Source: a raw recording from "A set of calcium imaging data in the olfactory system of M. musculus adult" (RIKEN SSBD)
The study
In vivo two-photon GCaMP imaging at several levels of the adult mouse olfactory system, comparing activity during nasal airflow (natural breathing, artificial sniffing or continuous flow) and during odors at several dilutions.

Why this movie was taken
It is one trial of a series pairing guaiacol 1:1000 or acetophenone 1:100 with periodic airflow (one artificial sniff per 0.6 s) or continuous airflow. Here the labels indicate guaiacol with continuous airflow; the odor itself may be pulsed. The cells are mitral/tufted cells of the olfactory bulb, probably their dendrites in glomeruli (inferred); the GCaMP variant is not recorded. Both panels show the same 509 x 24 µm strip. Top: fluorescence, fixed contrast. Bottom: dF/F against the 47-52 s mean (black no change; red, yellow, white increasing; blue, cyan decreasing), blurred by 4 µm, detector offset not subtracted. Each of 207 frames averages 3 scans, 0.106 s apart, covering 47.0-68.8 s of a 76 s recording. Odor onset is not recorded; about 54 s is inferred from sampled trials of the series. There is no motion or bleaching correction, so drift or tissue movement can appear as dF/F change. It was not selected for its content and may be uneventful.

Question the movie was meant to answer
Does fluorescence along the strip change around the odor period under continuous airflow, and if so where, when and in which direction?

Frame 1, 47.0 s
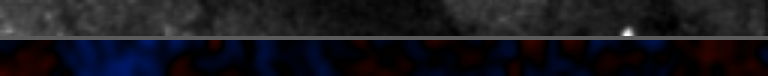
Mitral and tufted cells, the output neurons of the olfactory bulb, are at rest or firing at a background rate here, before the inferred odor onset near 54 s. Each normally sends an apical dendrite into one glomerulus, where axons of sensory neurons sharing one odorant receptor release glutamate onto it. Depolarization and spikes admit calcium, which GCaMP reports with a lag; periglomerular and short-axon cells restrain the response and can push it below baseline. In other work, patterned or steady nasal airflow alone drives sensory axons in about half of the glomeruli [PMC13116878], so sniffing itself can pace the bulb. Continuous flow removes the imposed sniff rhythm, and this trial asks what guaiacol adds or suppresses under it.

The strip crosses broad, mottled patches of GCaMP-labelled neuropil, probably glomerular dendritic tufts. A narrow seam, a dim gap and a sharp oblique edge beside a broad dim zone mark likely glomerular borders, 60–100 µm apart along the strip for the largest patches. One compact bright spot, cut by the strip's edge, might be a small process or a strongly labelled cell fragment; brightness alone does not show activity. Fluorescence lies close to its 47–52 s mean, except for a dip of about 5% in the neuropil near one end. That could be slightly lower ongoing calcium or tissue movement; one frame cannot separate them, and nothing yet indicates an odor response.

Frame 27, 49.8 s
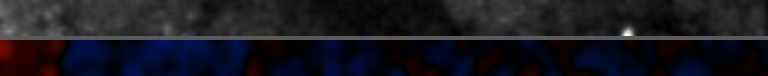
The mitral and tufted tufts still show only background activity, but it appears organized by glomerulus. The neuropil just beyond a narrow dim gap rises weakly at about 47.4 s and to about 7% at 48.8 s, returning near baseline within about half a second each time, while the patch across the gap stays slightly low. At 48.2 s that patch rises to a similar level with its neighbour weakly following, and at 49.1 s it rises on its own. By 49.8 s both are slightly low and the small patch at that end of the strip is modestly raised instead. These edges follow dim seams in the neuropil.

In other work, tufts within one glomerulus share sensory input and are coupled by gap junctions and glutamate spillover, so they tend to depolarize together; brief spontaneous bursts would probably look like this. The compact bright spot holds still, arguing against a large sideways shift, though small local or depth movement remains possible. These changes precede the inferred odor onset, so they set the background against which any guaiacol response must be judged.

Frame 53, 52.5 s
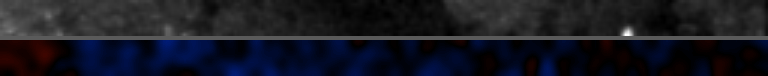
The mitral and tufted tufts remain at background, with fluctuations of up to about 9% and no sustained trend. At 50.0–50.1 s the near-side patch and the neuropil beyond the dim gap rise almost together, the near-side patch slightly first. At 51.1 s the near-side patch rises alone and stops sharply at the gap, while a separate patch at the far end rises with it. Both are gone by 51.6 s. The neuropil beside the broad dim zone has its own brief rise at 51.9 s. At 52.1 s a fainter rise spans the gap, and by 52.5 s most of the neuropil near the gap is slightly below its mean.

The patch-by-patch timing fits brief bursts of shared input or coupled firing within each glomerulus, probably spontaneous. The earlier dip in the near-side patch was therefore not lasting suppression. All these changes are little larger than the frame-to-frame flicker, so slight depth movement from the animal's breathing or pulse could contribute. Guaiacol is still not expected, and only a larger or longer change would stand out.

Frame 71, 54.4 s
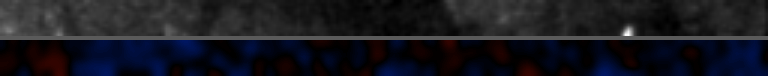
The mitral and tufted tufts show no guaiacol response up to 54.4 s. Their fluorescence still moves weakly around baseline and is near it again along most of the strip. No regular 0.6 s pulsing has appeared since 47.0 s, whereas companion trials of these glomeruli with periodic sniffs pulse at that rate before the odor; continuous flow has evidently removed the sniff rhythm here. As 54 s is only the inferred onset, and odor transport, receptor transduction and GCaMP all add delay, this silence does not yet mean the glomeruli ignore guaiacol.

The small end patch and its neighbour on the near side of the dim gap take opposite signs for a while, meeting at a sharp seam. The end patch is raised and the neighbour low at 52.5 and 53.5 s; they swap at 53.8 s and swap back by 54.1 s. Over the whole pre-odor period, however, the two are essentially uncorrelated, which fits separate glomeruli with their own ongoing input better than inhibition between them. The weak rise across nearly the whole strip at 53.1 s fits shared drive or movement better than odor-specific input.

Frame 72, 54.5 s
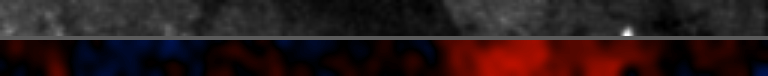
The mitral and tufted tufts of one broad territory switch on together, probably the start of the guaiacol response. Between 54.4 and 54.5 s, GCaMP fluorescence jumps from baseline across the neuropil around and to one side of the compact bright spot, well above earlier flicker. The rise starts abruptly where this neuropil meets the broad dim zone, while the opposite half of the strip stays near baseline.

A calcium rise within about 0.1 s suggests a synchronous burst, probably sensory axons releasing glutamate onto many tufts at once. Two stronger areas with a slightly weaker stretch between them could be two co-activated glomeruli or uneven dendrites within one. The neuropil's dim hollows brighten little and keep their places, so sideways shift is unlikely; local depth movement is less likely but not excluded. The timing suits the inferred onset near 54 s plus delay, but one frame cannot show whether the response lasts.

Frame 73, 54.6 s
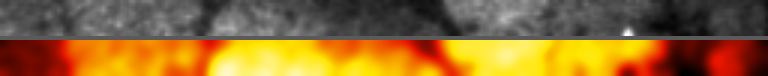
Mitral and tufted tufts in several glomerular territories are now strongly activated, about 0.1 s after the first one. The neuropil beyond the dim gap, at baseline at 54.5 s, now matches or exceeds the territory that led. The near-side patch rises less, and the small end patch barely. The opposite half was therefore later, not unresponsive.

This probably reflects broad sensory input from guaiacol, with receptor affinity and local inhibition setting each glomerulus's delay and strength. A pressure pulse at odor switching could also drive many glomeruli. Steps at the earlier seams support separate territories. The broad dim zone also rises, perhaps through sparser dendrites or out-of-focus light from active neighbours.

The dim tissue just past the compact bright spot stays near baseline, arguing against stray light, and the mottled texture brightens in place, arguing against sideways movement. The bright spot gains little relative to its own baseline, so it may be inactive.

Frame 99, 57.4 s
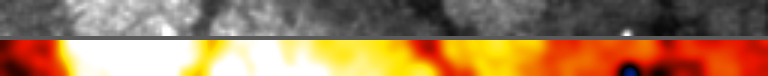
The glomerular tufts now fire in a regular train, five pulses by 57.4 s, at about 54.8, 55.4, 56.0, 56.6 and 57.2 s. Their 0.6 s spacing equals the artificial sniff period, although no such rhythm was present before the odor. Pulsed delivery of guaiacol, or sniff pulses switched on with it, probably drives each burst. The animal's own breathing is unlikely, because it produced no such pulsing beforehand and companion trials keep the same spacing.

The near-side patch was late by only about 0.1 s, and by 54.7 s it is among the strongest responders with the neuropil beyond the dim gap, both exceeding 150% in places at each peak. The small end patch joins the first pulse strongly, then answers later ones at only about 30% or less, while its neighbour across the seam stays high. That contrast strengthens the case for separate glomeruli; receptor adaptation or local inhibition could curb its later responses. The leading territory peaks slightly ahead of its neighbours in every cycle, so at 57.4 s it is already falling while they are still near their peak.

A compact structure at the strip's edge within the near-side patch, faint before, brightens with the pulses and stays brighter between them, perhaps an active tufted cell or thick dendrite. The older bright spot dips slightly as the tissue shifts by about half a micrometre toward the end patch.

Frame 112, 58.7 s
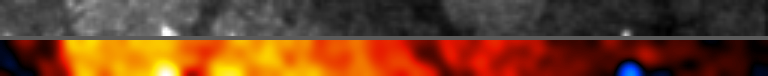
The mitral and tufted tufts keep pulsing on top of a sustained rise, with two more bursts at about 57.9 and 58.5 s. The spacing remains 0.6 s, so the same external pacing, odor pulses or sniffs, probably still drives them. Between bursts the near-side patch and the neuropil beyond the dim gap fall only to about 55–65% above baseline, so calcium does not clear within one cycle. The falls fit clearance in a fast GCaMP, and the neuropil texture stays in register between peaks and troughs, so movement need not explain them.

At 58.2 s the leading territory already turns up while its neighbours are still falling. This repeats a steady lead of about 0.07 s, as expected if its sensory input arrives sooner; in other work input latencies differ between glomeruli by tens of milliseconds [PMC8059884].

A sharp step splits that leader into a stronger round part and a weaker part near the bright spot, favouring two glomeruli. The small end patch gives a weak late pulse in each cycle, about 0.1 s behind the near-side patch. The bright spot keeps fading because the tissue has slid about 1 µm and carried it toward the strip's edge, so its loss does not show inhibition.

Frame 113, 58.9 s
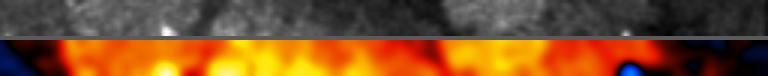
The mitral and tufted tufts of the leading territory begin the next pulse first, as they have in each earlier cycle. Between 58.7 and 58.9 s, calcium in its round part rises from about 24 to 65% above baseline and in its weaker part near the bright spot from about 11 to 41%. The neuropil beyond the dim gap is just turning upward, while the near-side patch is still finishing its fall and the small end patch slips to about baseline.

The opposite changes are therefore one shared 0.6 s cycle caught at slightly different phases rather than independent firing. Earlier arrival of sensory input in the leader is the likely cause, although local inhibition could delay the others. A strip-wide depth movement would not produce such a repeatable order. The leader's two parts rise together but keep a sharp step between them, which fits neighbouring glomeruli with shared drive and different response strengths. The leader had been returning to nearly the same peak for the last few pulses, so strong progressive receptor adaptation is unlikely there. The bright spot's low signal follows the tissue shift and says little about its activity.

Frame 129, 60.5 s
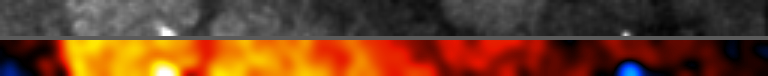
The mitral and tufted tufts complete three more pulses, peaking at about 59.1, 59.7 and 60.2–60.3 s, which makes ten since the response began. The spacing is still 0.6 s, the artificial sniff period, so the pulses are probably paced by odor delivery or by sniffs during the odor rather than by the animal's own breathing. Companion trials with guaiacol or acetophenone under either airflow also give ten such pulses.

The near-side patch and the neuropil beyond the dim gap pulse hardest and stay raised in the troughs, while the small end patch and the dim tissue past the bright spot drop to about baseline. The round leading territory still peaks near 95% above baseline each time but falls to about 20–30% between, so input in each pulse persists while its sustained calcium has diminished. It is only weakly raised at 60.5 s because it falls earlier than its neighbours.

Dim tissue joins in, so out-of-focus light or some depth movement may add to the signal. The texture does not jitter with the pulses, however, and the order of territories repeats, so movement is not the main cause. The bright spot is now low because the tissue has shifted by about 1.3 µm.

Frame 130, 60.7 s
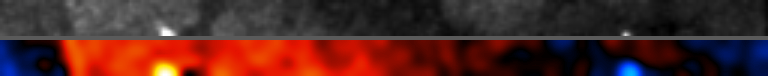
The mitral and tufted tufts fall past the level at which each earlier pulse turned upward, so the next burst seems to be missing. Between 60.5 and 60.7 s, the near-side patch drops from about 68 to 39% above baseline and the neuropil beyond the dim gap from about 60 to 34%, lower than in any trough so far. The round leading territory keeps only a faint rise and reaches baseline at its lower edge. With its usual 0.6 s cycle it should already have been rising again. The small end patch and the opposite end of the strip dip slightly below baseline.

The simplest reading is that the pulsed drive has stopped and the tufts are clearing the calcium left by the last burst. The first two territories remain raised mainly because they started from a higher level. The fall is as fast as those between earlier pulses, so no movement needs to be invoked, though a small depth change cannot be excluded. The compact structure in the near-side patch stays brightest; a dark flank beside it reflects the tissue shift that has built up.

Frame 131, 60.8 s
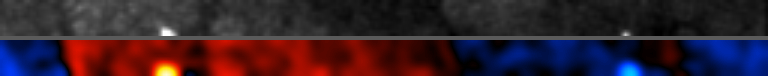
The mitral and tufted tufts keep clearing calcium without a new burst, and the territory that led the response now falls below baseline. Between 60.7 and 60.8 s, its GCaMP fluorescence goes from about 6% raised to about 5% lowered across nearly its whole width. The near-side patch and the neuropil beyond the dim gap halve their remaining rise to about 20%, on the same smooth decay.

The leader crosses baseline first partly because it leads each cycle and starts from a lower trough. Falling beyond baseline needs something more, either less sensory drive than before the odor or inhibition from periglomerular and short-axon cells. The lowered zone begins sharply where the leader meets the broad dim zone, which stays faintly raised, so the change follows a glomerular border. A uniform depth movement would not respect that border so well, although unsubtracted detector offset mutes changes in dim tissue. The compact structure in the near-side patch dims by a smaller fraction of its signal, so its calcium clears more slowly than that of the surrounding tufts.

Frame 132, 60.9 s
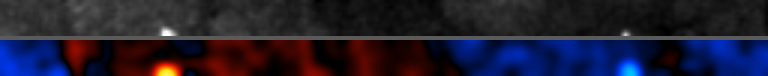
The mitral and tufted tufts that held the strongest response now return almost to their pre-odor level. Between 60.8 and 60.9 s, the near-side patch and the neuropil beyond the dim gap both fall to about 7% above baseline. The near-side patch stays weakly raised along its seam with the small end patch, while a band just inside dips slightly below baseline. Both territories follow a decay with a time constant of about a quarter of a second since the last pulse, as expected if drive stopped abruptly and GCaMP reports calcium clearance. The next burst of the 0.6 s train is now overdue.

The leading territory deepens to about 10% below baseline and the small end patch to about 15%, so they have moved from decay into an undershoot while their neighbours are still clearing. This uneven fall argues against uniform depth movement as the cause. The compact structure stays strongly raised while the tufts around it quiet. It pulsed with them earlier, so it is probably a responding cell or thick dendrite with slower calcium clearance.

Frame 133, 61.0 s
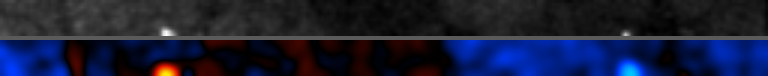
The mitral and tufted tufts of the near-side patch and the neuropil beyond the dim gap have now settled around their pre-odor level, while the leading territory sinks to about 15% below its own. Between 60.9 and 61.0 s, the first two lose their remaining average GCaMP rise, keeping only faint patches and a thin raised stripe at the seam with the small end patch. The last pulse peaked about 0.7–0.8 s ago and the 0.6 s cycle has missed a beat, so the paced excitation has probably ended.

The leader's deeper dip still stops sharply at the broad dim zone, and it continues a steady decline well beyond flicker. The border fits a glomerulus with reduced background input or lingering inhibition after strong activation. Movement is a weaker explanation because the tissue's sideways shift has stopped growing. The compact structure dims but stays clearly raised, clearing its calcium several times more slowly than the surrounding tufts.

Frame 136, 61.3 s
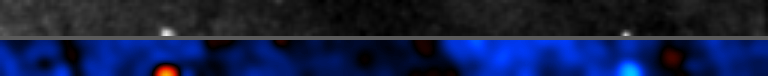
The mitral and tufted tufts of the near-side patch now follow the leading territory below their pre-odor level. From 61.0 to 61.3 s, GCaMP fluorescence there sinks from about baseline to about 10% low, and the raised stripe at the seam with the small end patch fades. The neuropil beyond the dim gap goes to about 7% low, while the leader sinks further, to about 20% low.

Calcium clearance alone would return these tufts to baseline, so an undershoot probably means less background firing than at 47–52 s. Weaker sensory drive is a good candidate, since calcium suppression in these cells usually accompanies reduced glutamate input [PMC8059884]; lingering periglomerular and short-axon inhibition is another. Bleaching is too slow for this step. In companion acetophenone trials the near-side patch does not undershoot, but after guaiacol it does so repeatedly, which argues for an odor-dependent effect over drift. About 1 s has passed since the last pulse, so the response has probably ended.

The leader's sharp border with the dim zone may be exaggerated, as unsubtracted detector offset mutes changes in dim tissue. The compact structure is still raised but has lost roughly a quarter more of its signal in this interval.

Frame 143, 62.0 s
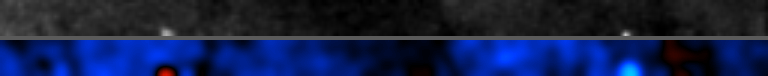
The mitral and tufted tufts stay below their pre-odor level through 62.0 s, so the undershoot is sustained rather than the bottom of one pulse. The leading territory reaches its lowest point, about 20% down, at 61.3–61.7 s and has just begun to ease by 62.0 s. The near-side patch and the neuropil beyond the dim gap instead keep sinking, to about 16% and 12% down. The displayed dips understate true changes because detector offset is included. With no strip-wide pulse for about 1.8 s, the response has ended or paused. Reduced sensory drive or lingering inhibition could hold firing down, with its own timing in each glomerulus; correcting for the slight tissue shift leaves the dip unchanged.

The small end patch rises briefly toward baseline at 61.5–61.6 s and is low again by 61.8 s, changing little across the seam. This resembles its weak pre-odor fluctuations, so it may be a small local burst, but it is close to flicker. The far end has already recovered most of its dip.

The compact structure fades steadily, with a time constant of about 1 s against a quarter of a second in the tufts, which fits slow calcium clearance in a separate responding cell or process.

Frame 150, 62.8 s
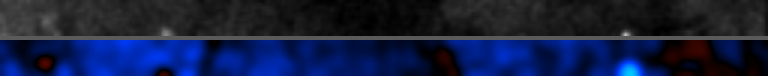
The mitral and tufted tufts remain below their pre-odor level, but recovery has begun in some territories and not in others. The near-side patch holds an almost constant dip of about 17% through 62.8 s, and the neuropil beyond the dim gap stays about 12% down. In the leading territory, both the round part and the weaker part toward the older bright spot climb steadily, each recovering about 5 percentage points since 62.0 s. The far end returns nearly to baseline. With no strip-wide pulse for about 2.5 s, lowered background firing explains this best. The different rates suggest that inhibition lifts, or background input returns, separately in each glomerulus, with the leader's two parts changing together.

The compact structure in the near-side patch has faded to about baseline, so its slow signal has largely ended. A small spot inside the small end patch becomes faintly raised from about 62.3 s, but it rises as the patch around it lifts, so it may be a fixed local offset from the tissue shift rather than one active dendrite. Intermittent faint rises along the leader's border with the broad dim zone also fit that shift.

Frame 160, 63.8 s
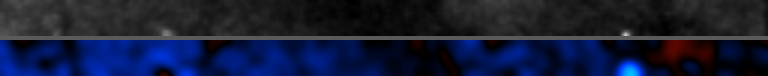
The mitral and tufted tufts remain mostly below their pre-odor level, and the undershoot eases at different rates. The near-side patch stays lowest, about 17% down from 62.8 s, with a lift to about 13% by 63.8 s. The round part of the leading territory continues its steady recovery, from about 12 to 8% below baseline, less than half of its deepest dip. With no strip-wide pulse for about 3.6 s, the guaiacol response has ended, and background input is probably returning or inhibition relaxing, sooner in the leader than in the near-side patch.

The dim tissue just past the older bright spot holds a faint rise, while that spot stays strongly lowered beside it. These lasting opposite changes so close together fit the small sideways shift of the tissue. The broad undershoot does not, because it covers whole territories and is unchanged when the shift is allowed for; a slight change in depth cannot be excluded.

The small spot in the end patch is back near baseline by 63.0 s, along with a dip of its patch. The compact structure in the near-side patch stays near baseline and shows no renewed activity.

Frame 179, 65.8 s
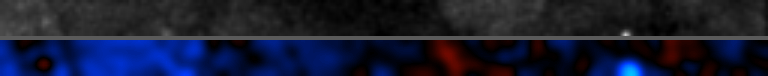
The mitral and tufted tufts now recover territory by territory, and no strip-wide odor pulse returns. The leading territory rises from its dip to about baseline by 64.1–64.8 s and stays there in a patchwork, whereas the near-side patch remains about 15% low through 65.8 s. The neuropil beyond the dim gap eases only slightly, mainly beside the gap. Background input may be returning, or inhibition lifting, in the leader first. Companion continuous-flow trials show a comparable dip and recovery of the leader after either odor, which makes uneven depth drift a weaker explanation.

The small end patch comes up to about baseline at 64.1 s and again at 64.8–65.2 s, dipping between and after, while its neighbour across the seam stays low. This resembles its weak pre-odor fluctuations, so its ongoing input probably persists.

The faint rises at the leader's border with the dim zone are now a steady stripe, and the older bright spot's loss lies slightly off its centre. Both fit the small tissue shift toward the end patch, though that shift accounts for only part of the stripe.

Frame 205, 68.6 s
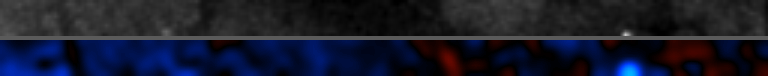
The mitral and tufted tufts remain quiet in the aftermath of the response, and recovery is still incomplete. The near-side patch stays lowest, creeping from about 16 to 12% below baseline by 68.2 s and easing to about 8% at 68.6 s, though a similar lift at 63.8 s did not last. The leading territory holds its patchwork around baseline, and the neuropil beyond the dim gap fluctuates slightly below it. Near-side firing has now probably stayed reduced for over 7 s, through weaker background input or lingering inhibition. Bleaching is unlikely to be the main cause, because the same patch stays slightly above baseline after acetophenone in companion trials; a small depth drift remains possible.

The small end patch reaches about baseline at 66.8 and 67.6 s, then dips, resembling its independent pre-odor fluctuations. The stripe at the leader's border and the older bright spot's loss hardly change, and the tissue shift has stabilized. With no strip-wide pulse for more than 8 s, the guaiacol response is over, having passed from synchronous activation through 0.6 s pulsing to an undershoot that recovers unevenly by territory.

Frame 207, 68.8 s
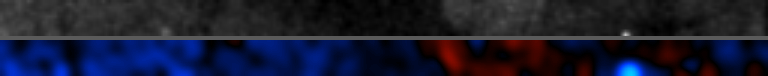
The mitral and tufted tufts remain in the uneven aftermath of the response, and the movie ends before they fully recover. The near-side patch sinks again from about 8 to 11% below baseline between 68.6 and 68.8 s, so the easing I noted at 68.6 s was mostly a fluctuation on a slow recovery. The round part of the leading territory becomes weakly raised, by about 5%, across more of its width at 68.8 s. Each step is close to flicker, so neither is a new response.

The lasting contrast is more informative: the leader is around or slightly above its pre-odor level, while the near-side patch is still below. Reduced background input or inhibition probably outlasts the odor longer in some glomeruli than in others. The stripe at the leader's border and the older bright spot's loss show that a small tissue shift persists, but it does not account for the near-side dip, which also follows guaiacol in companion trials. The synchronous burst and 0.6 s pulsing remain stronger evidence of an odor-period response than this undershoot.

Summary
Mitral and tufted cells carry odor information out of the olfactory bulb. Each normally sends a dendritic tuft into one glomerulus, where sensory axons excite it and local interneurons restrain it. From 47.0 to 54.4 s, GCaMP in the tufts, as inferred from the mottled patches, fluctuated weakly, patch by patch and without a regular rhythm. At 54.5 s one broad territory switched on, about 0.1 s ahead of most of the strip. Ten pulses followed, 0.60 s apart, peaking from 54.8 to 60.3 s on a sustained elevation. The leader kept a lead of about 0.07 s in every cycle. After the last pulse calcium cleared with a time constant of about a quarter of a second, and most tufts fell below their pre-odor level by 61.3–62.0 s. The leading territory regained baseline by about 64–65 s, while the near-side patch was still about 10% low at 68.8 s. Paced sensory drive, followed by reduced background input or inhibition, probably explains this sequence. The tissue also slid by about 1.3 µm during the response, which explains the bright spot's fading but neither the pulses nor the broad undershoot.

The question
Answered for where, when and in which direction. Nearly the whole strip rises from 54.5–54.6 s, most in the near-side patch and the neuropil beyond the dim gap, which exceed 150% in places, then in the leading territory. It pulses until about 60.3 s, falls below baseline (lowest about 20% down in the leader) and recovers unevenly. The rise is convincing because it is large, abrupt and ordered by territory while the texture stays in place. A second guaiacol trial with continuous flow repeats it closely. Periodic-airflow trials of the same glomeruli pulse every 0.6 s before and after odor, by at most about 20% before it; here that rhythm is absent outside the odor period. The 0.6 s pacing during odor is therefore probably imposed, by odor pulses or by sniffs switched on with the odor, so this trial does not show a response to an unpulsed odor stream. Odor onset is not recorded, and no continuous-flow trial without odor was compared. The territory pattern differs with acetophenone, which supports a guaiacol contribution.

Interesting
1. The response is paced at exactly the sniff period although the airflow is labelled continuous, with ten pulses in this and five companion trials. I am confident that the pacing is external, but not whether odor concentration, flow or both are pulsed. Recording nasal pressure and odor concentration, with a pulsed blank, would separate these.

2. Glomeruli keep a fixed order within each cycle: the leader is first, the small end patch last, about 0.2 s later. The end patch responds strongly only to the first pulse. Receptor affinity, input latency and adaptation or local inhibition could set this. Confidence is high for the order, low for the cause. Imaging sensory axon terminals and blocking GABA receptors would test it.

3. Suppression after the odor depends on territory and odor. The leader dips after guaiacol or acetophenone in continuous flow, but the near-side patch dips after guaiacol and not after acetophenone. Bleaching or drift would not predict this. In other work, suppressed calcium in these cells usually accompanies reduced glutamate input [PMC8059884], so less sensory drive is a good candidate. Confidence is moderate; glutamate imaging with a calcium-insensitive reference label would decide.

4. A compact structure in the near-side patch pulses with the tufts but fades with a time constant of about 1 s. It recurs in companion guaiacol trials, including one with little tissue shift, so it is probably a responding tufted cell or thick dendrite rather than something shifted into focus. Volumetric imaging with a structural label would identify it.

